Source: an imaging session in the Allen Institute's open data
# Three unequal beats for every flash, and a see-saw between two small groups of inhibitory cells

A grating flashed once every three quarters of a second. The inhibitory population in this mouse's primary visual cortex did not simply rise and fall with it. It rose three times per flash, in one large beat flanked by two small ones, and the third rise came while the screen was blank.

Only about one cell in fifteen followed the flash strongly. These cells lay in the deeper part of the recording, and they moved against a group in layer 1, near the surface. The two groups were active at opposite points in the flash cycle, preferred opposite orientations, and parted ways for half a minute after strong bouts of movement. When the flashes ended, the deep group sank while the layer 1 group, and most other cells, shot up. Cortical inhibition here looks like a broadly shared pulse with two partly opposed minorities.

## The cells and the task

Cortical inhibitory neurons come in several families. Parvalbumin cells inhibit the cell bodies of excitatory neurons. Somatostatin cells inhibit their dendrites, and many send axons up to layer 1. VIP cells mainly inhibit somatostatin cells. Layer 1 has inhibitory residents of its own, most of them marked by the gene Ndnf.

In this seven-month-old male mouse, a calcium indicator, jGCaMP8s, was targeted to all of these families at once. Any family name attached to a group below is therefore a guess. The recording followed 812 cell bodies for an hour, at eight depths from 41 to 316 µm, in a column 400 µm wide. "Deep" here thus means roughly lower layer 2/3. Each cell was sampled 9.5 times a second. Response sizes are percentages of a cell's baseline fluorescence, corrected for background glow from surrounding axons and dendrites.

The mouse was at an early stage of learning to report visual changes. A stationary grating appeared for 250 ms, followed by 500 ms of grey, 4,802 times. After ten or more flashes the grating turned by a right angle, 281 times in all, and a prompt lick earned water. There were four gratings. By the usual convention, 0° and 180° are vertical and 90° and 270° are horizontal, and the members of each pair presumably differ in where the stripes fall.

In the first 28 minutes the mouse answered 59% of changes and 18% of comparable repeats. After that it answered 16% and 2%. It almost never ran. It shuffled restlessly on its wheel through the first half and was mostly still in the second, so stillness largely coincided with disengagement.

## 1. The population beats three times per flash

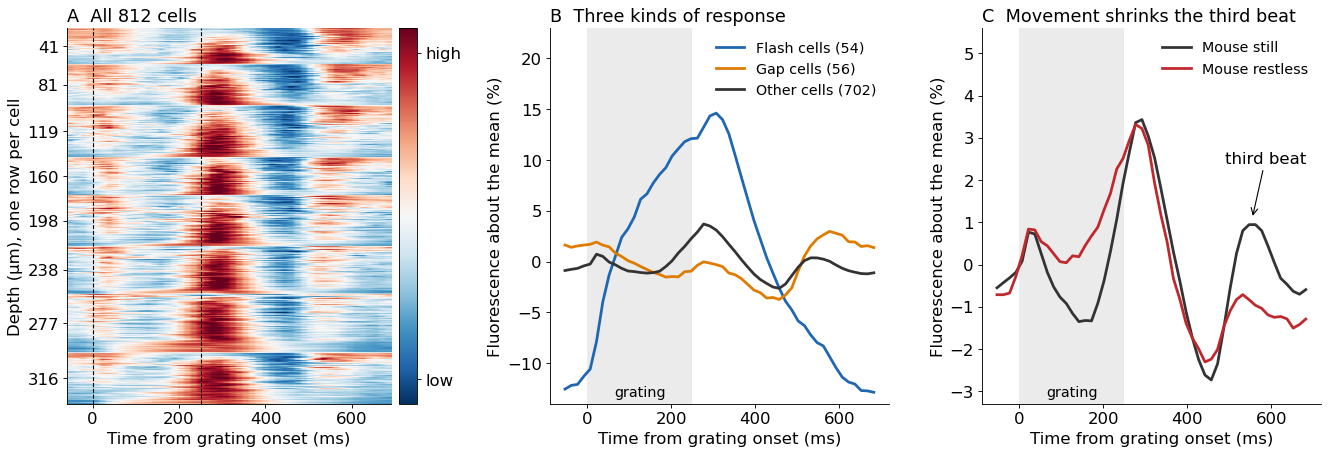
Averaged together, the bulk of the cells peaked about 35, 285 and 545 ms after each grating appeared (panels A and B). The middle beat stood about 3.6% above the mean, the other two less than 1%. The rise into it was reliable in 84% of cells, and about a quarter of cells reliably showed all three rises.

Three evenly spaced beats in 750 ms give a 4 Hz component. It was detectable in 93% of cells, and 92% of those kept within 30 ms of a common phase. In 43% of all cells it was stronger than the modulation at the flash rate itself. On 85% of single flashes, the population's beat fell within 30 ms of its usual time. About 70% of this component came from the middle beat and the trough after it, so it shows shared timing more than sustained oscillation.

The 4 Hz component was small, about 2.4% from trough to crest in a typical cell. It was twice as large in the three deepest planes as in the upper four, and arrived there roughly 15 to 25 ms earlier than at 41 µm. Absolute times may read some 20 to 30 ms early, because the first responses came sooner than vision plausibly allows.

The first two beats fall near the grating's appearance and disappearance, but prompt edge responses cannot be the whole explanation. The second beat began to climb about 70 ms before the grating vanished. The third followed a deep trough at 455 ms and matched nothing on the screen. This rebound was reliable in 61% of cells.

The background glow carried the same rhythm, at about three quarters of the size, but does not account for all of it. The rhythm was larger in the cell body than in its surroundings for 85% of cells, and two thirds of cells kept it when the whole surrounding signal was subtracted.

Other work shows that mouse visual cortex can oscillate at 3 to 5 Hz after a stimulus (Einstein and colleagues, 2017), and that familiar stimuli evoke oscillations near 5 Hz that are tightly locked to the stimulus (Gao and colleagues, 2021). One possible mechanism here is a circuit that rebounds about a quarter of a second after each volley, perhaps through the loop between cortex and thalamus. But there was no sign of a free-running 4 Hz rhythm, and with only one flash timing, delayed responses to the grating's onset and offset would fit as well.

## 2. Movement damps the rebound, but a new grating leaves the rhythm largely intact

When the mouse was still, the rebound into the third beat measured 2.9%. During several seconds of continuous shuffling it measured 0.85% (panel C above). The trough between the first two beats also filled in, while the main crest kept its height above the mean. The difference held within the second half of the session, so it is not slow drift. It also argues against stray screen light or brain motion as the source: the first should ignore the mouse's state, and the second should grow with movement.

The 4 Hz component differed by about 3% among the four gratings, and was at most about 15% weaker on a missed change than on the repeats before it. It therefore does not need the recent repetition of one pattern. It could still reflect familiarity built over days, since no unfamiliar grating was shown.

Arousal probably depolarises thalamic and cortical neurons and weakens their tendency to pause and rebound. That is an inference, as the wheel and the licks were the only measures of arousal available.

## 3. A deep minority carries the flash, and part of layer 1 fills the gaps

Weak responses were widespread: 62% of cells were reliably higher around the end of a flash than just before it, and 17% were reliably lower. Strong responses were rare. Only 54 cells, 7% of the total and the tail of a continuum, rose by more than half the standard deviation of their own activity. I call them flash cells.

All but one flash cell lay at 198 µm or deeper. Their median rise was 23%, against 1.5% in the remaining cells, and they supplied 40% of the summed positive response. A typical flash cell rose on 83% of flashes. It climbed throughout the grating and decayed smoothly afterwards, and only two of the 54 showed the rebound.

Suppression ran the other way with depth, from 40% of cells at 41 µm to 4% at 277 µm. In the top two planes, roughly layer 1, 56 of 167 cells were reliably pushed down by the grating, by about 3%, and peaked during the grey. I call them gap cells. Without the background correction only 36 of them dipped, though nearly all still rose late in the gap.

Large isolated calcium events were uncommon. The median cell produced roughly 0.6 per minute, depending on the threshold, and a typical one was about 70% high and 1.2 s wide. Most of the signal was graded, as expected of neurons that fire continually and vary their rate. The sparseness of this population lies in how few cells the grating drives hard.

The flash cells resemble somatostatin cells, which are known to respond well to large gratings and to become more active with familiar ones (Hayden and colleagues, 2021). The gap cells sit where Ndnf cells live. Some could be VIP cells, which in this task are suppressed by familiar images and ramp up between them (Garrett and colleagues, 2020).

## 4. The two groups prefer opposite orientations

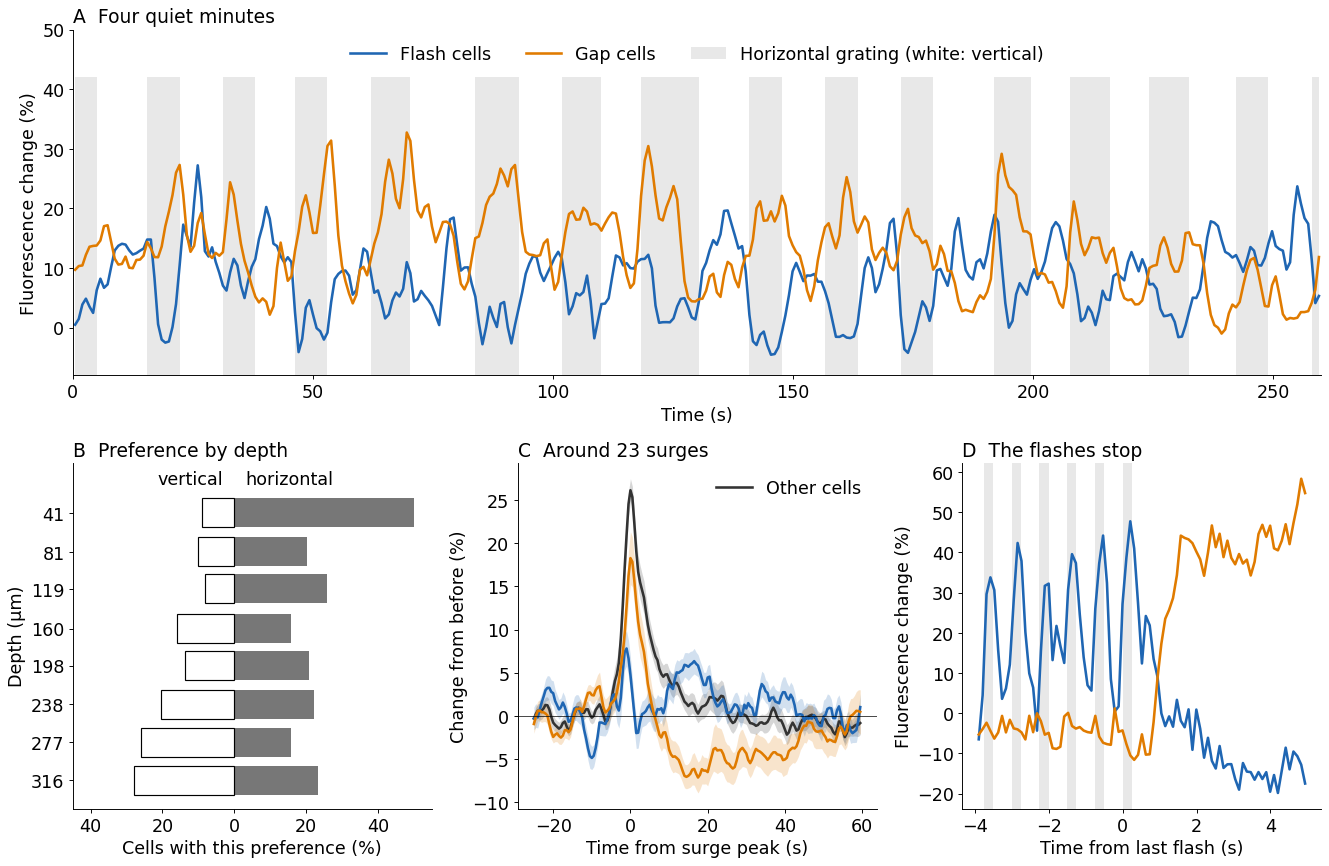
Across the column, 41% of cells distinguished vertical from horizontal. In the three deepest planes the preferences were nearly balanced, 85 cells for vertical and 69 for horizontal. At 41 µm they were lopsided: 39 of 46 selective cells were more active during horizontal gratings (panel B).

The two groups were defined without reference to orientation, yet they split cleanly. Of 43 selective flash cells, 36 preferred vertical. Of 36 selective gap cells, 33 preferred horizontal. As the gratings alternated in quiet periods, the groups traded places (panel A). The opposite preferences were present with or without correction for background glow.

The gap cells' preference depended on state. In the still mouse they averaged 17% during horizontal gratings and 8% during vertical ones. In the moving mouse they averaged 8% and 7%, and the preference was nearly gone.

A simple mechanism would be that gap cells inherit their preference, inverted, from the flash cells. Vertical gratings drive the deep cells harder, and those cells may inhibit layer 1. Such wiring exists: in auditory cortex, somatostatin cells strongly inhibit layer 1 Ndnf cells and control their sensory responses (Abs and colleagues, 2018).

Two results qualify this reading. First, a fixed mirror image does not fit. The flash cells kept their full orientation difference, about 7 points, during movement, when the gap cells lost theirs. And the gap cells' preference lay in their sustained level, while their dip at each flash was the same for both orientations.

Second, the evidence from moment-to-moment fluctuations is mixed. With stimulus and movement accounted for, the two groups were anticorrelated at −0.35, whereas other deep cells correlated with gap cells at +0.49. But the negative sign depends on the background correction. Without it the value was +0.29, against +0.84 for random groups at similar depths. The two groups are unusually uncoupled, and may be opposed.

## 5. Surges and the end of the flashes tip the see-saw

Twenty-three times in the hour, the population surged for about 8 s, and 86% of cells took part. Nineteen surges coincided with strong wheel movement. The time around these surges made up 6% of the session but held about a quarter of a typical cell's large events.

Over the few seconds around the peak, gap cells rose by 16% and the unclassified majority by 23%. Flash cells rose by only 4% (panel C above). So the two groups do not always move oppositely, and a common arousal input can probably lift both.

The aftermath was opposed. From 10 to 30 s after the peak, gap cells lay 5.5 points below their earlier level, falling in 19 of 23 surges. Flash cells lay 3.2 points above theirs, rising in 17 of 23. Continued shuffling and the gratings on screen explained about half of that rise, but only a quarter of the gap cells' fall. The other cells were close to baseline by then, while gap cells took about 45 s to recover. One guess is that arousal has two phases here: a brief, broad excitation, then a longer spell in which more active deep cells hold layer 1 down.

The end of the session provided a natural test (panel D). About a tenth of a second after the next flash would have come, gap cells began to climb. Within a second they had gone from −10% to +44%. Their sustained rise exceeded any during the hour of flashes. In all, 48 of 56 gap cells rose, with no increase in wheel movement, and so did three quarters of the other cells. Of the 54 flash cells, 51 fell, though only 33 did without the background correction.

The flash train thus seems to hold much of the inhibitory population down, and a half-second gap is too short to release it fully. This happened only once, however, and the onset of the flashes at the start of the session barely lowered the gap cells.

## 6. A new grating takes over at once, while calcium lags

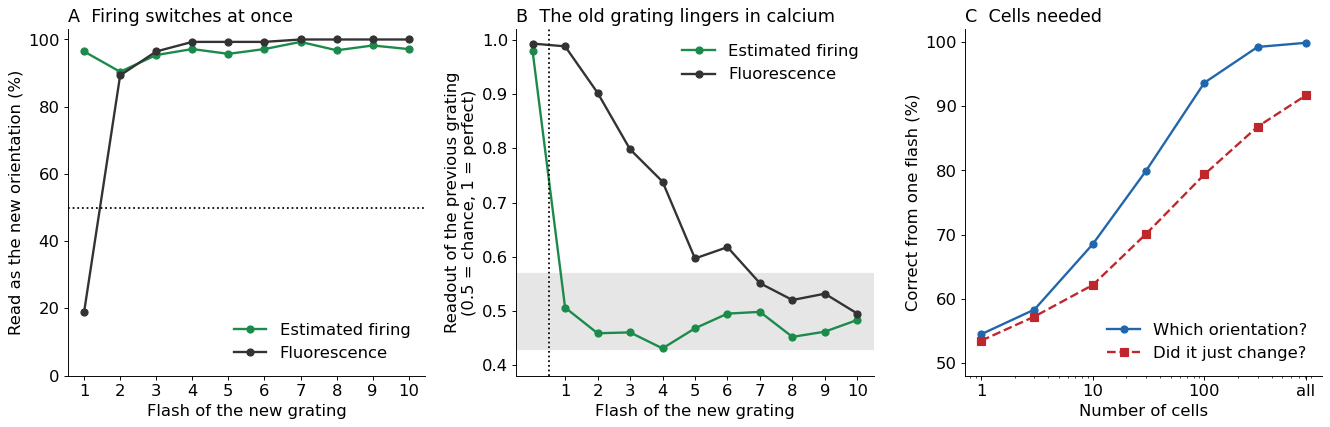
Once a grating had repeated a few times, its orientation was easy to read from a single flash. On held-out flashes, one random cell gave 55% correct, ten gave 68%, thirty gave about 80% and a hundred about 95% (panel C). The 54 flash cells alone gave 97%. The full population also told apart the two gratings of the same orientation about 99% of the time, so pooling of local inputs does not seem to erase stripe position from these cells.

After a change, the fluorescence lagged the screen. On the first flash of a new grating, it still read as the old orientation about 80% of the time, and the old grating's stripe position stayed readable for about five seconds (panels A and B).

The cells themselves switched at once. The rise in fluorescence on that first flash read as the new orientation 97% of the time. Firing, estimated by removing the slow decay of calcium, gave 96%. Even the gap cells, whose fluorescence crossed over only around the third flash, favoured the new orientation from the first. Estimated firing no longer resembled the old grating's pattern, although it kept some information about that grating for two flashes, perhaps through adaptation. The apparent memory is therefore mostly lingering calcium.

A change also altered the responses that followed. Across 157 changes with no licking, the unclassified majority rose by 2.8% on the last old flash and 4.4% on the first new one, a gain due mostly to the 90° grating. They then barely rose at all on the next two flashes, and recovered by about the eighth. Flash cells followed the same course on top of their larger response, from about 24% to 27% and then 21%. Leftover calcium exaggerates the dip, but estimated firing also fell, by 10 to 20%. A brief enhancement by the new grating, followed by mild network suppression, fits better than steady fatigue with repetition.

## 7. The cells register changes that the mouse ignores

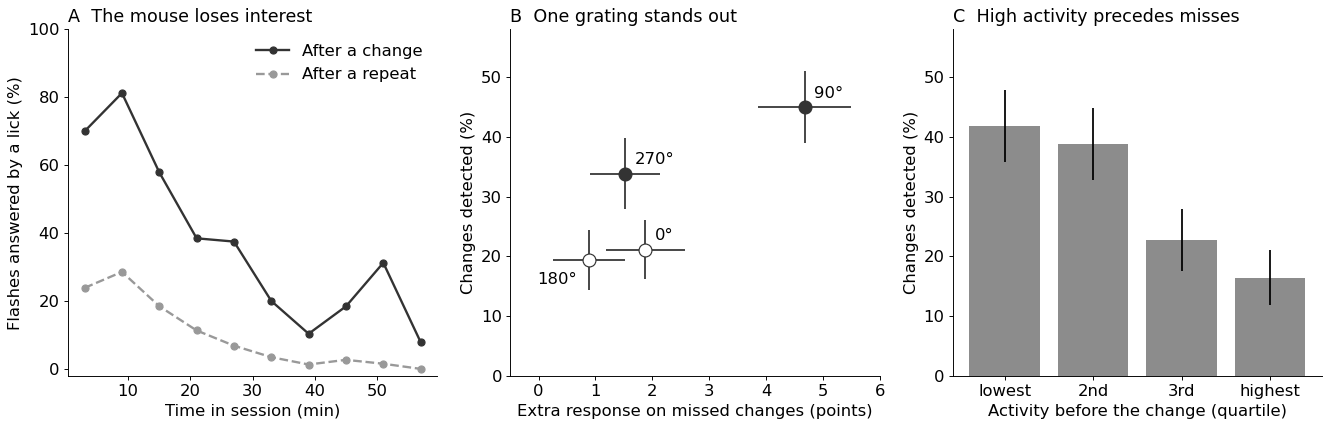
Telling a change from a repeat took more cells than telling orientation: a hundred gave about 80% correct, and all of them about 90%. The population signalled a change on 93% of those the mouse reported, and also on 78% of those it missed. It did so on only 2% of repeats, and on 2% of the repeats that the mouse wrongly licked at. The signal followed the screen, and most of the decline in performance (panel A) probably arose beyond these cells, plausibly as thirst waned.

The four changes were not equal, though. The mouse detected 45% of changes to the 90° grating, 34% to 270°, 21% to 0° and 19% to 180°. The 90° grating also stood out in cortex. A change to it raised the population 4.7 points more than its repeats did, against 0.9 to 1.9 points for the other three, which could not be ranked (panel B). These responses come from missed changes only, so licking and reward cannot explain them. A stronger cortical response may make that grating easier to notice. But the mouse also licked most at its repeats, 13% against 4 to 8%, so part of the advantage is a bias to lick.

The state before a change mattered too. When the unclassified majority was in its quietest quarter during the preceding 1.5 s, the mouse detected 42% of changes. In the most active quarter it detected 16% (panel C). The effect was modest after allowing for movement, recent licking, session half and grating (p about 0.02). High inhibitory activity may mark a distracted state without causing the miss.

## What this suggests

This is one column in one mouse, and no connection was tested. It shows a shared, flash-locked pulse with a rebound, a small deep group that follows the grating, and a layer 1 group that often does the opposite. If those groups are somatostatin and Ndnf cells, both inhibit the upper dendrites of excitatory neurons, the second far more slowly (Abs and colleagues, 2018). The see-saw would then change the kind of inhibition those dendrites receive, according to what is on the screen and how recently the animal stirred. Identifying these same cells by their genes would test that guess directly.

